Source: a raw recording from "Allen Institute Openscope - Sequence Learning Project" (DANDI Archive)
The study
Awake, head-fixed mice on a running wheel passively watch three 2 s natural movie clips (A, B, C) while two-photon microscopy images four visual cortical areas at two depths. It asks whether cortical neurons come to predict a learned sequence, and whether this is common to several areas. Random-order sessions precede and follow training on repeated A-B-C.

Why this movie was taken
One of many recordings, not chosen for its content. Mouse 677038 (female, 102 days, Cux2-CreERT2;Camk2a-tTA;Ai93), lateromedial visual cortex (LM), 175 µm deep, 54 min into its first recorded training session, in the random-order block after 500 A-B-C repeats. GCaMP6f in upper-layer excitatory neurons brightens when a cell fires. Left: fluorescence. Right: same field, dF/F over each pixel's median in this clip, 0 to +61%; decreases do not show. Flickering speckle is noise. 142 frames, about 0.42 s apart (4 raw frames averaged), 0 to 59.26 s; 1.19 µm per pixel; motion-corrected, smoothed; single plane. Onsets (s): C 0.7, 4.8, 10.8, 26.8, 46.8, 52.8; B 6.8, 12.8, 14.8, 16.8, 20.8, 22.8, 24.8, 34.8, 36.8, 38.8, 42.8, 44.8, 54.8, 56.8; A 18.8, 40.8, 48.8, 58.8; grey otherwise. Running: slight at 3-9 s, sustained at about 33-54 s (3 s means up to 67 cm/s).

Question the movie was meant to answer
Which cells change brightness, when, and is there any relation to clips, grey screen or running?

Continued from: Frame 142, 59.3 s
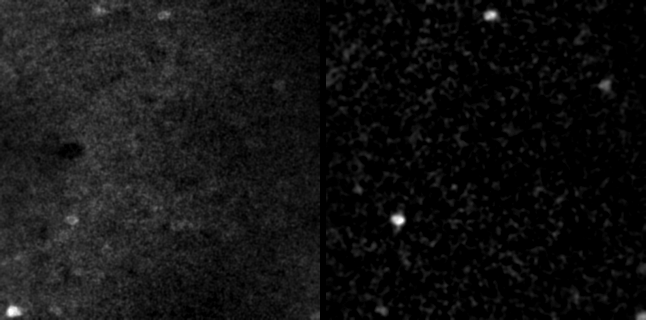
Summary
LM's layer 2/3 excitatory neurons fire sparsely: firing opens voltage-gated calcium channels, GCaMP6f brightens, and clearance returns it to baseline over about a second. Here, brief bursts passed between small groups against a weakly active neuropil. A lower-edge neuron fired 0.5 to 0.7 s into five of six C clips (1.3, 5.5, 11.3, 47.5, 53.4 s), and an upper-right one about 1 s into five of six (1.7, 5.9, 11.8, 27.7, 53.8 s). Before running, B recruited weak cells: an upper-left soma early, and lower-right, upper-right and right-edge somata late (18.5, 24.8, 26.5 s). A multi-cell burst in grey came at running onset (33.6 s). During running, a lower-left neuron flared 0.9 to 1.1 s into four of five B clips (35.7, 37.8, 39.9, 45.8 s) and weakly in the other (44.1 s); a central-right and a lower-right cell followed late in all five. Two running A clips drew closely similar groups about 1.2 s in (42.0, 50.0 s). By 51.3 s, grey was silent despite running. After running stopped, clip-timed activity continued without the lower-left flare.

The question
Partly. Clip content relates best to a few cells: the two early C neurons; the lower-left B neuron; the late-B cells, of which the lower-right one fired with and without running; and A cells, including a lower-right corner cell up in all four A clips, weakly in the first. Grey allowed scattered bursts, one neuron below the centre firing in three grey periods and in no clip (4.2, 30.3, 33.6 s), or silence (51.3 s). Running accompanied some stronger responses but did not sustain firing alone. The lower-left neuron's resting ring stayed in the plane throughout and the tissue pattern hardly changed, so depth movement does not explain its flares. One running bout and few repeats prevent firm conclusions; learned expectation cannot be tested here.

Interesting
First, different cells fire at different moments within a clip, early then late in B (45.8, 46.7 s), and in a fixed order in C (11.3, 11.8 s). This could divide each clip among cells by its changing content, or reflect recurrent sequences. Confidence is moderate. Averaging many trials, then reversing or freezing the clip, would separate these.

Second, B recruited partly different cells in the two states: the lower-left and central-right neurons clearly only with running, the upper-left and right-edge ones mainly without. In other work, running raises some cells and lowers others in every mouse visual area tested, LM included [PMC8967903], perhaps through neuromodulators or inhibition. Confidence is low to moderate, because there was one bout and time is confounded with it. Alternating running and rest over many trials would test it; silencing candidate inputs could then identify the route.

Third, the corner cell, very bright and filled, stayed flat at rest but rose by about 40% with the lower-left neuron in the first three running Bs (35.7, 38.2, 40.3 s), and hardly in the last two. It may share B drive that then adapts. Excess indicator or chronically raised calcium could also blunt its signals. Confidence is low, since its high baseline makes dF/F hard to compare. High-resolution z-stacks, post-hoc nuclear staining and targeted electrophysiology would distinguish these.

